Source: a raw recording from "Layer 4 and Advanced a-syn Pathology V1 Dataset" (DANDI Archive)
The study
Alpha-synuclein preformed fibrils, which seed Lewy-like aggregates, were injected into mouse primary visual cortex (V1), and neuronal calcium was imaged there in vivo: layer 4 at 3-6 months after injection, and Thy1-jRGECO1a mice at 11-13 months.

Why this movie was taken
It is one of many runs collected to follow neuronal activity at an advanced stage after injection. It is a spontaneous activity run, 13 months after injection, in live Thy1-jRGECO1a mouse 1159; the file does not say whether this mouse got fibrils or was a control. Two-photon imaging of jRGECO1a, a red calcium indicator in excitatory neurons that brightens when they fire; it does not label aggregates. Left: fluorescence, fixed contrast. Right: rise above baseline (dF/F against each pixel's 30th percentile in this clip), black 0% to white +19%; fine speckle is noise and embossed edges are tissue motion. The clip covers 0 to 59.6 s in 150 frames, an excerpt of a longer run (raw frames 2160-2759 of 3000, 10 per s, 4 averaged per frame), rigidly aligned and smoothed, so brief events are blunted. Bleaching is not corrected. Scale not recorded. The excerpt was not chosen for its content and may be uneventful.

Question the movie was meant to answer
Does calcium fluorescence change in this field of V1 during a spontaneous run, and if so where, when and in how many structures?

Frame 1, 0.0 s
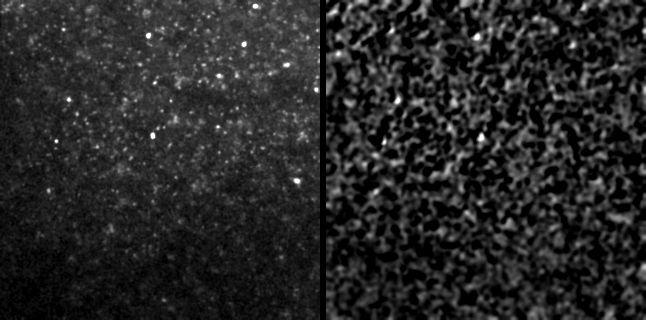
This is a living patch of mouse primary visual cortex, where excitatory neurons carry jRGECO1a, probably mixed with unlabelled inhibitory cells, glia and vessels. When a neuron fires, voltage-gated channels admit calcium, the indicator binds it and brightens, and pumps and buffers then restore rest over a fraction of a second to seconds. Without a stimulus, recurrent cortical input and arousal still drive firing. The run asks how much of that ongoing activity appears 13 months after injection; in fibril-injected mice, alpha-synuclein inclusions could disturb synapses and excitability, but this animal's treatment is unknown.

Excitatory cells and their processes give a dim, grainy neuropil, with few clearly outlined cell bodies and weaker signal toward one side of the field. The compact bright puncta are too small and intense to be read confidently as active somata; they may be lysosomal indicator deposits or age-related lipofuscin, both known from other work, and they cannot be read as synuclein aggregates.

The network shows no convincing activity yet: the dF/F map is mostly speckle, and its brightest spots sit on or just beside these puncta, as slight tissue displacement or early, unbleached signal would produce. A calcium event would have to rise and decay on its own in later frames.

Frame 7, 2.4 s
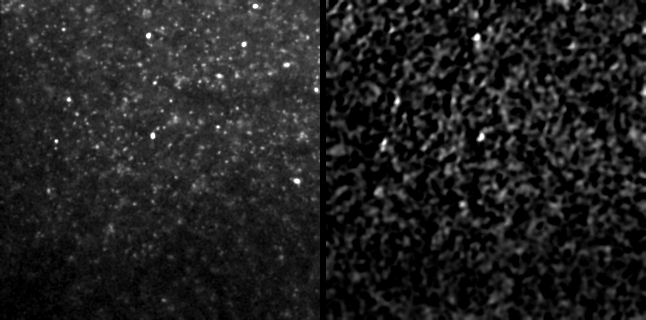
The excitatory network shows no clear neuronal firing in this interval. The spots that stay high in dF/F are the same few puncta throughout, holding nearly steady for 2.4 s. A brief jRGECO1a transient would normally be visibly decaying by then, although sustained firing could prolong it. Several of these spots also lie on the same side of their puncta, which fits tissue sitting slightly away from its baseline position better than calcium entering separate cells together. The effect is weak or absent at other equally bright puncta, so the tissue may be deforming unevenly, which rigid alignment cannot remove. This strengthens the earlier motion explanation, though unbleached signal could add to it.

The neuropil looks slightly and diffusely raised around 0.8–1.2 s, then falls back. Weak shared input to many dendrites and axons could do this, but so could a small focal shift. With no soma or process standing out, it cannot be counted as an event.

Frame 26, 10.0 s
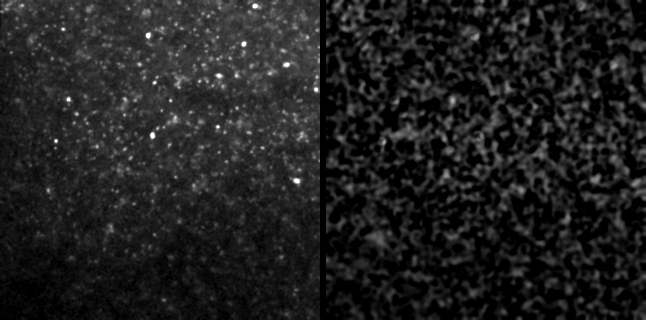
The excitatory network still shows no convincing firing; the main event is an abrupt, brief movement of the tissue around 7 s. The dF/F spots beside the puncta stay strong to about 6.4 s, then swing to a different side of several puncta at 7.2 s, when a lateral punctum that had been quiet gains an edge too. They turn back and stand as narrow upright edges at 8.0 s, then weaken until they are faint by 10.0 s, while the puncta themselves remain about as bright. Edges that rotate together around separate structures fit one shared displacement, as a jerk and slower drift of the brain would give, far better than calcium entering and leaving independent neurons. Bleaching may add to the slow loss but cannot make edges change sides.

The neuropil is diffusely raised by about 2% from 3.6 to 5.6 s, a little more in the dim tissue, dips at 6.4 s, lifts again at 7.2 s with the movement and falls back by 8.0 s. Weak shared synaptic input could do this, but the second lift arrives with the jerk, so a focal shift is at least as likely there. At 10.0 s a soft, faint patch appears in the dim region, with no clear soma beneath it; one frame cannot separate it from noise.

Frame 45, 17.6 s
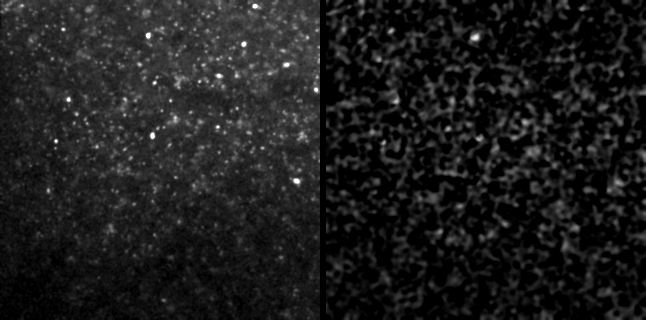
The excitatory network still shows no convincing firing; the tissue appears to have shifted again. By 11.2 s, dF/F is high again at four of the same puncta, on or just to one side of each. Three of these spots weaken by 13.6–15.2 s while one stays distinct, then they partly recover unevenly: more than one is stronger at 16.4 s, but mainly one stands out at 17.6 s. Several bright neighbours barely respond, and no soma or process lights up between them. Shared synaptic drive could in principle synchronise separate structures, but the repeated one-sided offset favours small, uneven brain movement, perhaps from posture, breathing or vessel-diameter changes, none of which is measured here. Bleaching alone cannot explain signal that returns.

The neuropil lifts slightly at 12.8–13.2 s and is at its lowest so far at 14.0–14.4 s, just below baseline. Around 16.8 s it rises along one lateral edge of the field only, by about 2%, and subsides by 17.6 s, with little sideways movement. Local synaptic input to that region could do this, as could a slight tilt through focus. The soft patch in the dim tissue at 10.0 s is gone by 11.2 s.

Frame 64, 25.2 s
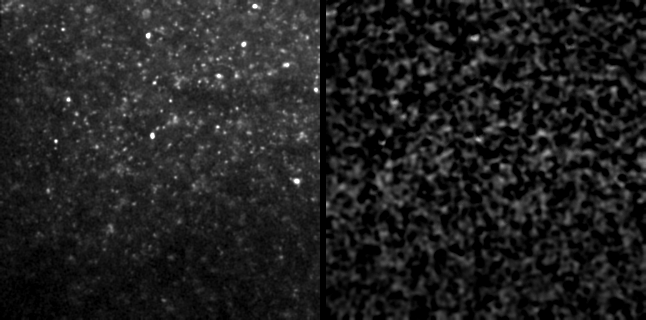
The excitatory network still shows no convincing firing; the same four puncta carry most of the dF/F signal, and it rises and falls again. The spots are weak at 18.8 s, return together at 20.0 s, and fade by 24.0 s, though one is distinct again by 25.2 s. At 20.0 s the background speckle also takes on a slanted grain across much of the field, as a brief shift of the whole tissue would produce and firing in a few cells would not. The spots do not keep the same ranking, with the one toward the weaker-signal flank strongest at 21.6 s, which fits uneven deformation.

One spot behaves differently: in the dimmer tissue, with no granule beneath it, a small patch brightens at 20.8–21.2 s and subsides by 21.6–22.0 s. That is a plausible time course for calcium in a process or small soma, but it rises only marginally above the largest random fluctuations and happens once, so it stays a candidate.

The neuropil is diffusely raised by about 1% from 19.6 to 22.0 s, low at 22.8 s, then raised by a similar amount at 25.2 s. Weak shared synaptic input could drive this, but it is no larger than earlier fluctuations. Spiking may be too sparse, brief or out of focus to detect, so silence is not proven.

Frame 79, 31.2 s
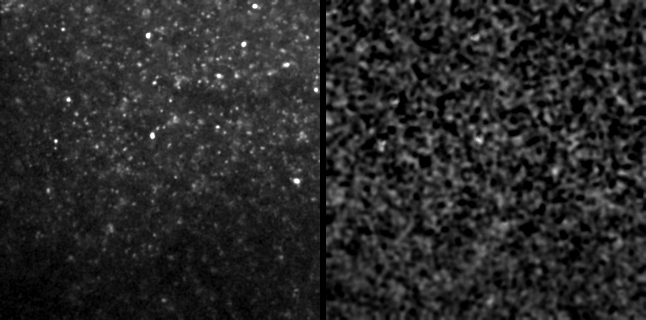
The excitatory network still shows no convincing firing, although the neuropil fluctuates and ends this interval diffusely raised. It lifts first at 26.4–27.2 s, by 1–2% over the field and more along one lateral edge, with little accompanying movement, and is low again by 28.0 s. It is then partly up at 28.8–30.4 s and highest at 31.2 s, at nearly 3%, including in the dim flank. Shared synaptic input, for example with a change in arousal, could raise calcium in many fine dendrites and axons without any soma standing out; in other work, V1 neuropil fluctuates coherently over at least 200 µm [PMC5519560]. A small focal shift or a change in light reaching the detector could also contribute, and the last rise has not yet shown its decay.

The puncta again behave as moving tissue: the central one carries a curved edge at 27.2 s and a crescent at 30.4 s, rather than brightening throughout. At 31.2 s the dF/F spots at the four familiar puncta are all offset the same way, which fits a common displacement better than independent calcium entry. A soft spot away from these puncta appears at 31.2 s, but a single frame cannot establish a transient.

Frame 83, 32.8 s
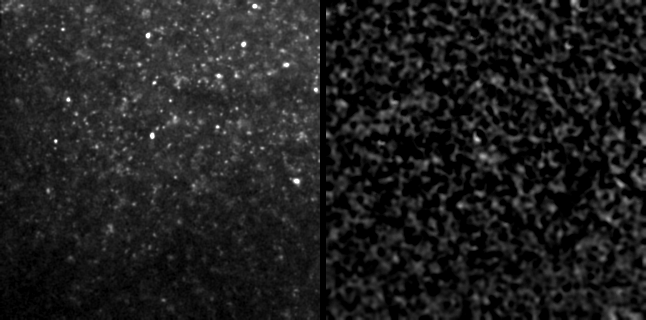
The excitatory neuropil completes a brief, field-wide rise and fall. It is already high at 31.2 s, peaks near 3% at 31.6–32.0 s, including in the dim flank, drops at 32.4 s and is low by 32.8 s. A shared burst of synaptic input could raise calcium in many fine dendrites and axons and clear on this timescale. The tissue barely moves sideways and its granules keep their outlines meanwhile, so movement explains this rise less well than earlier changes. The gain in signal is about equal in bright and dim tissue, whereas stronger excitation should brighten each region in proportion. Calcium is therefore a reasonable reading, but a small focal shift or extra background light remains possible.

One soft patch, over a granular cluster in the brighter tissue, stands out at 32.0–32.4 s and is weaker at 32.8 s. It could be a small calcium rise in a soma or dendrites, yet it barely exceeds the speckle.

The familiar puncta show bright edges beside dark ones, as displaced tissue would, and they outlast the neuropil rise. The soft spot at 31.2 s did not persist, and a new one near the central punctum at 32.8 s needs confirmation.

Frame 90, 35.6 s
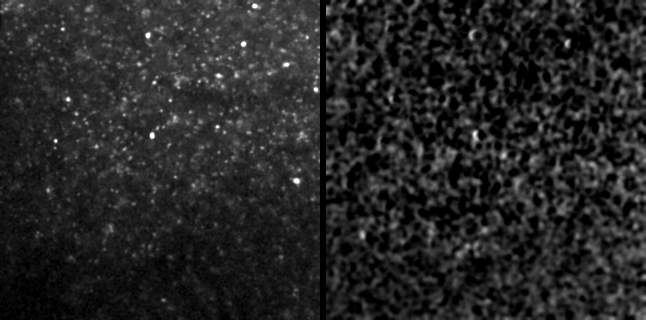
The excitatory neuropil begins a second diffuse rise, but tissue movement accompanies it, so firing is still not established. After a small, brief lift at 33.6 s, the neuropil is low at 34.4–34.8 s, then climbs by about 2% at 35.2–35.6 s, most clearly in the dim flank and along one lateral edge. Shared synaptic input could load many fine processes with calcium. However, the central punctum's bright edge swings to a new side, with a dark side opposite, and crescents strengthen at two other familiar puncta as the neuropil rises. A shift that also changed focus would explain both, and low baseline fluorescence in the dim flank exaggerates small changes in dF/F. This step-like movement sets the rise apart from the one at 31–32 s, when the tissue was almost still, so the two need not share a cause.

The soft spot beside the central punctum fades by 33.6 s. A lateral punctum flares on one side at 34.0 s and fades by 34.8 s, probably with local displacement. A compact spot in the dim tissue, away from the familiar puncta, appears at 35.2 s and persists at 35.6 s. It could be local calcium in a process, or a granule moving into focus; its decay is not yet seen.

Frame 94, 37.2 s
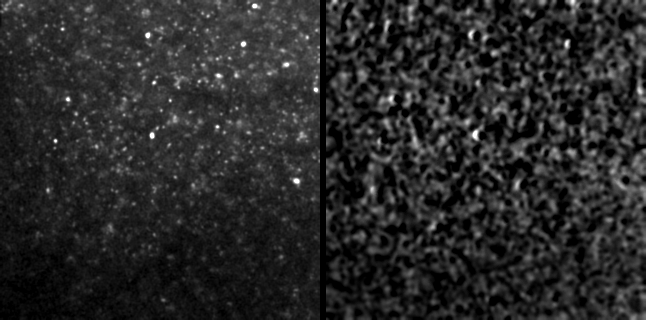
The excitatory neuropil does not finish its second diffuse rise: it sags only slightly at 36.0–36.8 s, from about 2% to 1.5%, mostly in the dim flank, and then climbs further at 37.2 s, to nearly 3% and more along one lateral edge. Partial calcium clearance followed by new shared input could produce this, but the tissue's position changes too: the crescents at the familiar puncta fade at 36.0–36.4 s, return by 36.8 s and are strong at 37.2 s. By then the central punctum has a sharp bright edge with a dark side opposite, and some bright neighbours that had barely responded show similar pairs. Displacement involving more of the tissue explains this better than several cells firing together, and may carry some of the neuropil lift through a focus change.

The compact spot in the dim tissue weakens at 36.0 s and is lost in the speckle by 36.4 s. It does not clearly return when the crescents do, so a small calcium transient in a process remains possible. However, it faded alongside the crescents, and a granule leaving focus would look the same. At 37.2 s a thin slanted streak appears beside a granule in the brighter tissue; its process-like shape is suggestive, but it arrives with the movement.

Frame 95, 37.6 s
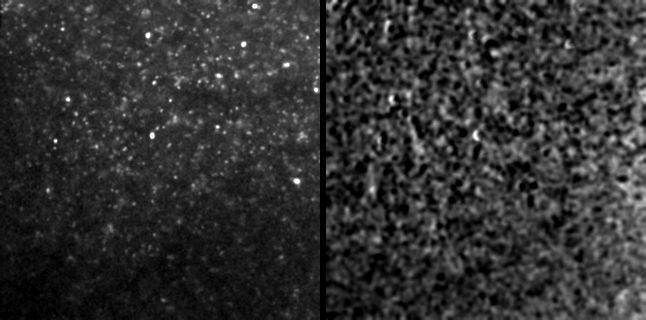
The excitatory neuropil continues the lift that began at 37.2 s, now unevenly: dF/F is raised by about 4% over the field but nearly 7% along one lateral edge, where the rise spans both brighter and dim tissue. Low baseline fluorescence therefore cannot by itself account for the pattern. Shared synaptic input arriving more strongly on that side could load many dendrites and axons with calcium within 0.4 s, but a slight tilt of the tissue through focus would give a similar gradient.

The crescents do not grow with it. The central punctum keeps its bright edge, while several others weaken, and one neighbour's bright-dark pair gives way to dark spots. This loosens the link between neuropil rise and sideways displacement seen at 35.2–35.6 s, though movement in depth need not produce crescents. No soma or process stands out within the most raised region. Elsewhere, the slanted streak beside a granule persists for this second frame and could be a dendrite carrying calcium. Streaks as strong arise by chance in this recording, and a process tilting into focus would look alike, so it is a weak candidate. The edge-weighted lift remains a possible regional calcium rise, pending its decay.

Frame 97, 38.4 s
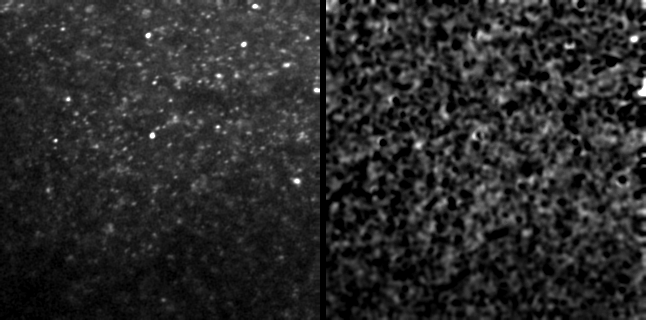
The tissue makes its largest disturbance so far here, while the neuropil rise passes its peak and starts to decline. The side-weighted rise is almost undiminished at 38.0 s, at about 4% overall and 6% along that lateral edge, and still near 3% at 38.4 s, when dark spots are scattered across the field. Calcium clearance could produce such a fall, but at the same time many fine granules smear along a common slanted direction, and a punctum near that edge has a dark centre with a bright rim at 38.0–38.4 s. Blur or defocus spreads fluorescence outward this way; calcium entry would brighten the structure itself.

The strongest dF/F lies at the punctum cut by the field edge, which shows more of itself as tissue slides into view. A smaller neighbour also brightens at 38.0–38.4 s, probably for a related reason. Because the rise peaks just before and during this disturbance, it may be partly a movement into another focal plane, which is known to change two-photon brightness on its own [PMC7318612], although a neural contribution cannot be excluded. The slanted streak in the brighter tissue contracts to a compact spot by 38.4 s, as a tilted process or granule passing through focus might; local calcium is also possible.

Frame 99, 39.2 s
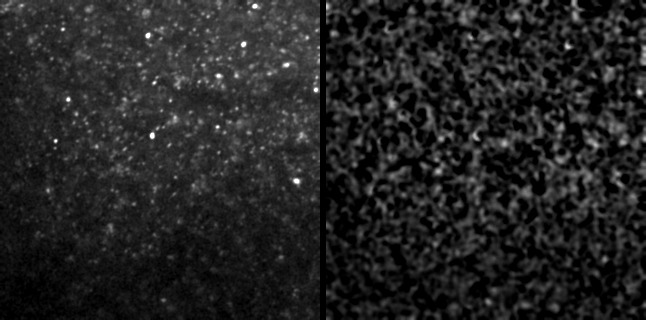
The tissue recovers from its larger movement, and the excitatory network still shows no convincing firing. The edge punctum's strong dF/F persists at 38.8 s but is almost gone by 39.2 s, as the punctum slides back toward its usual position. The punctum that had a complete bright rim keeps only a one-sided edge at 38.8 s, which then weakens, and the fine granules regain compact outlines. Probably blur or defocus resolves first, leaving a small sideways offset; the central punctum's persistent crescent supports that.

The neuropil keeps declining, from about 3% at 38.4 s to 2% at 38.8 s and 1.6% at 39.2 s, and its side weighting almost disappears. A decline spread over more than a second fits calcium clearance from fine processes, but it also tracks the tissue's return, so its origin stays unresolved. The compact spot in the brighter tissue is still clear at 38.8 s and lost by 39.2 s. Its decay would suit a small calcium transient, but it vanishes exactly as the tissue returns to focus and it lies beside a granule, so motion remains the likelier cause.

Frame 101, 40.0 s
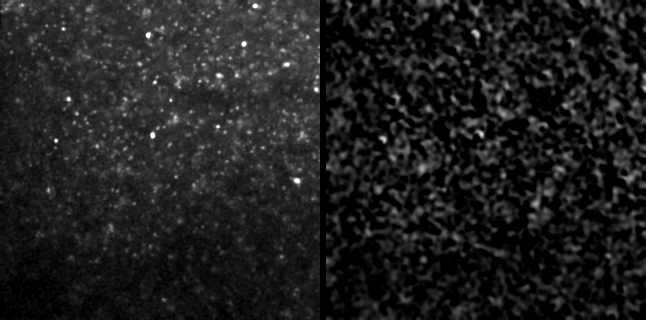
The excitatory network shows no convincing firing; the neuropil goes on declining smoothly, to about 1% above baseline at 39.6 s and 0.6% at 40.0 s, while the tissue moves to a new small offset. The central punctum's bright edge swings to its other side by 39.6 s and sharpens at 40.0 s. Edges also appear at 40.0 s on the same side of several familiar puncta, as the puncta themselves shift slightly that way. One common displacement explains this better than calcium entering separate structures together. It also means the recovery noted at 39.2 s overshot or gave way to another movement, rather than ending at rest.

With this fresh sideways shift the neuropil does not rise, so lateral displacement alone does not drive its diffuse lifts; focus change or shared synaptic calcium both remain possible. A soft, elongated patch lies near the border of the dimmer tissue at 39.6–40.0 s, where a dark spot sat at 39.2 s. It could be weak dendritic or somatic calcium, but it barely exceeds the speckle.

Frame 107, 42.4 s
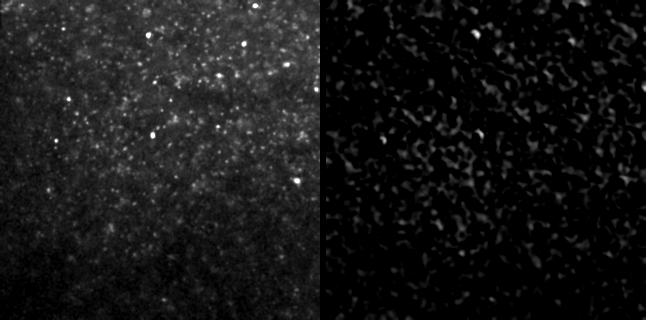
The excitatory neuropil keeps losing signal, quickly from 40.0 to 40.8 s, with a short pause, and again from 41.2 to 42.0 s, so that most of the field, especially the dim flank, lies about 2–3% below baseline by 42.4 s. Calcium clearing from fine processes as shared input wanes could contribute. However, so steady a loss across the whole field also fits a slow focal change or less light, and bleaching may add to it.

The tissue shifts again meanwhile. Edges at the familiar puncta fade at 40.4 s and are almost absent at 40.8 s; the central one returns at 41.2 s, and several more follow by 42.0 s, along with a slanted grain across the field. They strengthen as the neuropil falls, further separating sideways displacement from the diffuse signal.

The elongated patch near the dimmer border lasts through 40.4 s and is gone by 40.8 s, as is another soft patch nearer the field's middle. Both could be weak calcium rises, but neither clearly exceeds the speckle, so firing remains unproven.

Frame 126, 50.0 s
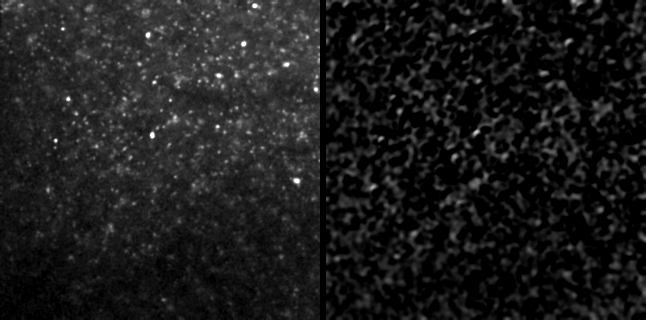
The excitatory neuropil climbs out of its trough but only back to about baseline. It stays 2% low to 43.2 s, recovers to baseline by 44.8–45.6 s, sags by almost 1% at 46.4–46.8 s, most in the dim flank, and touches baseline again at 49.6–50.0 s. Bleaching cannot reverse, so the earlier fall was not bleaching alone. Renewed shared synaptic input could load many dendrites and axons with calcium, but focus or light drift would give the same field-wide change, and no soma stands out.

The tissue moves to a new offset and largely holds it. The central punctum's bright edge switches sides by 43.6 s and stays there through 50.0 s while the neuropil fluctuates, so sideways displacement does not track the diffuse signal. A small spot in the dimmer tissue at 48.8–50.0 s sits on the same side of a granule, so it too is probably motion. A soft, rounded patch just below the central punctum at 47.6 s is soma-like but not clearly sustained at 48.8 s, so it does not establish firing.

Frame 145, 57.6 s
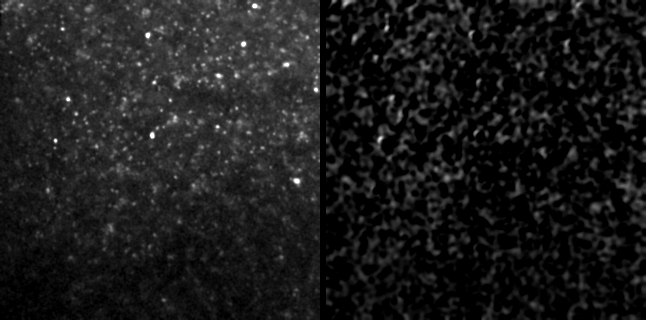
The excitatory neuropil rises and falls again, weakly, without any soma standing out. It lifts by about 1% at 51.6–52.4 s, including in the dim flank, eases, lifts a little again at 53.6–54.0 s, drops by 54.8 s, is lowest at 56.4 s, and is partly up at 57.6 s, mainly in the brighter tissue. Shared synaptic input could load and then clear calcium from many fine dendrites and axons over these seconds. The slanted grain at 52.4 s reflects an offset the tissue had already held for seconds, so no fresh sideways movement accompanies this rise; a focus or light change could still contribute.

The central punctum's edge stays on the same side through 56.4 s, even as the neuropil falls, and weakens by 57.6 s. Smaller granules keep edges on a similar side but take turns being strongest, as unevenly deforming tissue would. The granule in the dimmer tissue flares at 53.6 s and is gone by 55.2 s, again probably motion.

A different compact spot in the dimmer tissue appears at 55.6 s, is brightest at 56.0 s and fades by 56.8 s, while the tissue is almost still and the neuropil low. Calcium in a process is possible, but it lies by a granule, occurs once and is only modestly above noise, so firing is still unproven.

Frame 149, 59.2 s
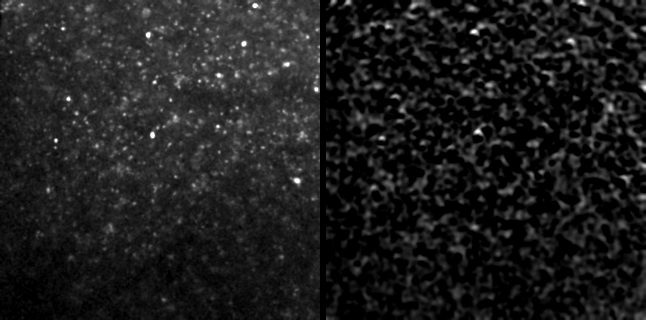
The tissue makes two quick movements here, and the excitatory neuropil falls and then recovers to baseline, so firing remains unproven. The first movement comes at 58.0 s: the central punctum's edge swings across and a lateral punctum gains a strong crescent, which it keeps through 58.4 s. By 58.8 s the tissue springs back, the lateral crescent disappears and the central edge returns to its former side; by 59.2 s it has gone further, with sharp edges on that same side of several puncta and a common grain in the speckle. These reversals in step across separate structures are what displacement produces, and independent neurons would not.

The neuropil drops from 57.6 s to 58.4 s, most in the dim flank, stays low at 58.8 s, and is only back at baseline at 59.2 s. Shared synaptic input could reload many fine processes within 0.4 s, but a focus change with the movement would do as well.

A soft, arched patch beside the central punctum lasts from 58.0 to 58.4 s and is gone by 58.8 s. It exists only while the tissue is displaced, so motion is likelier than dendritic or somatic calcium. No structure can be counted confidently as active, though sparse or brief firing could be missed.

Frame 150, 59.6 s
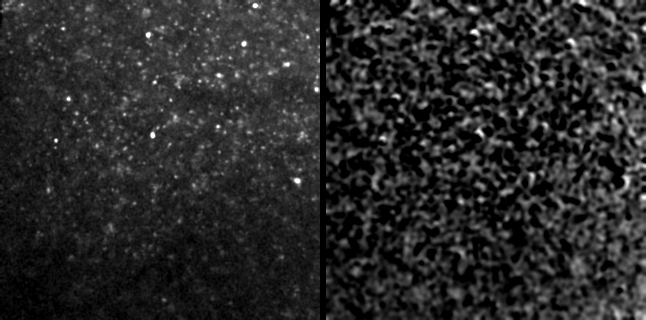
The excitatory neuropil brightens abruptly as the clip ends, from baseline to about 2.5%, and nearly 5% toward one lateral edge and the adjoining dim tissue. Shared synaptic input could load many dendrites and axons with calcium this fast, but the tissue shifts as well. The central punctum's edge swings partway around it, and the lateral punctum regains a crescent on its outer side with a dark area opposite. Smaller granules also gain outer-side edges. The speckle is also coarser because this last frame is averaged less. A sideways shift with a slight tilt through focus could explain all of this. Yet the same edge brightened most at 37.6 s, when the sideways offset was different, and at 16.8 and 26.8 s, when the tissue barely moved. So that region may instead receive its own synaptic drive, or be especially sensitive to focus.

A soft, rounded patch appears in the dim tissue, roughly soma-like, but its decay cannot be seen. Across the excerpt, diffuse fluorescence fluctuates repeatedly, yet no soma or process can be counted confidently as active. This shows no proven firing here, not silence, and says nothing about fibril effects.

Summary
In mouse V1, excitatory neurons carry jRGECO1a, which brightens when firing admits calcium and dims as pumps and buffers clear it. Synaptic input loads dendrites and axons too, so shared network drive can raise the whole neuropil; in other work V1 neuropil fluctuates coherently over at least 200 µm [PMC5519560]. Here it fluctuated by a few percent: up about 2% in the first 6 s, low by 14 s, up 3% at 31.2–32.0 s and low by 32.8 s; up 2% at 35.2–35.6 s with little decline before a larger rise, 4% overall and nearly 7% along one lateral edge, at 37.6–38.0 s; then a steady fall to 2% below baseline at 42.4–43.2 s, recovery to baseline by 44.8 s, small swings, and an abrupt edge-weighted rise at 59.6 s. The tissue also moved in quick steps near 7, 35–42 and 58–59 s, with most distortion at 38.4 s. Edges beside the bright puncta rotated with it, as displacement would produce. No soma or process gave a convincing rise and decay.

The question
The movie answers this partly. Fluorescence does change, but I can count no structure confidently as active. The clearest changes are diffuse. The 31–32 s rise is the best neural candidate: the tissue was nearly still, and signal rose about equally in bright and dim tissue, which argues against stronger excitation, though extra background light or a slight focus change remains possible. The 37.6 and 59.6 s rises came with movement, and shifts in depth can change two-photon brightness on their own [PMC7318612]. Local dF/F at the puncta is best read as motion. The best local candidates, brief spots at 20.8–21.2 and 55.6–56.4 s, came without a clear displacement but barely exceed noise; the streak and spot at 37.2–38.8 s and the patch at 58.0–58.4 s accompany movement. Large cell-sized transients are obvious in this mouse's recording a month earlier, so similar ones in focus would probably have been seen here, whereas sparse or weak firing could be missed. With treatment unknown, nothing follows about fibrils.

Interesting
1. The bright puncta, about 170 of them, all persist from start to end. jRGECO1a is known to accumulate in lysosomes in Thy1-jRGECO1a mice [PMC6181368], and lysosomal autofluorescence becomes commoner with age in mouse cortex [PMC10067636]. I am moderately confident the puncta are not active somata, but unsure of their identity. Emission spectra, unlabelled aged mice and LAMP1 staining would help, with phospho-synuclein staining to check any overlap with aggregates.

2. The neuropil rises most along the same lateral edge at 16.8, 26.8, 35.2–35.6, 37.2–38.0 and 59.6 s, sometimes with little movement and with different sideways offsets at 37.6 and 59.6 s. This could be regional synaptic drive or a region especially sensitive to focus; confidence in a neural cause is low. A calcium-insensitive reference channel, fast volume imaging, and pupil and running records would separate them.

3. A faint, rounded, soma-like body near the brighter margin stays visible without a clear dF/F rise, and few others are outlined. It could be a quiet neuron or an out-of-focus one; confidence is low. A z-stack, visual stimulation and post-hoc NeuN staining would test whether neurons here are silent, poorly labelled or lost.

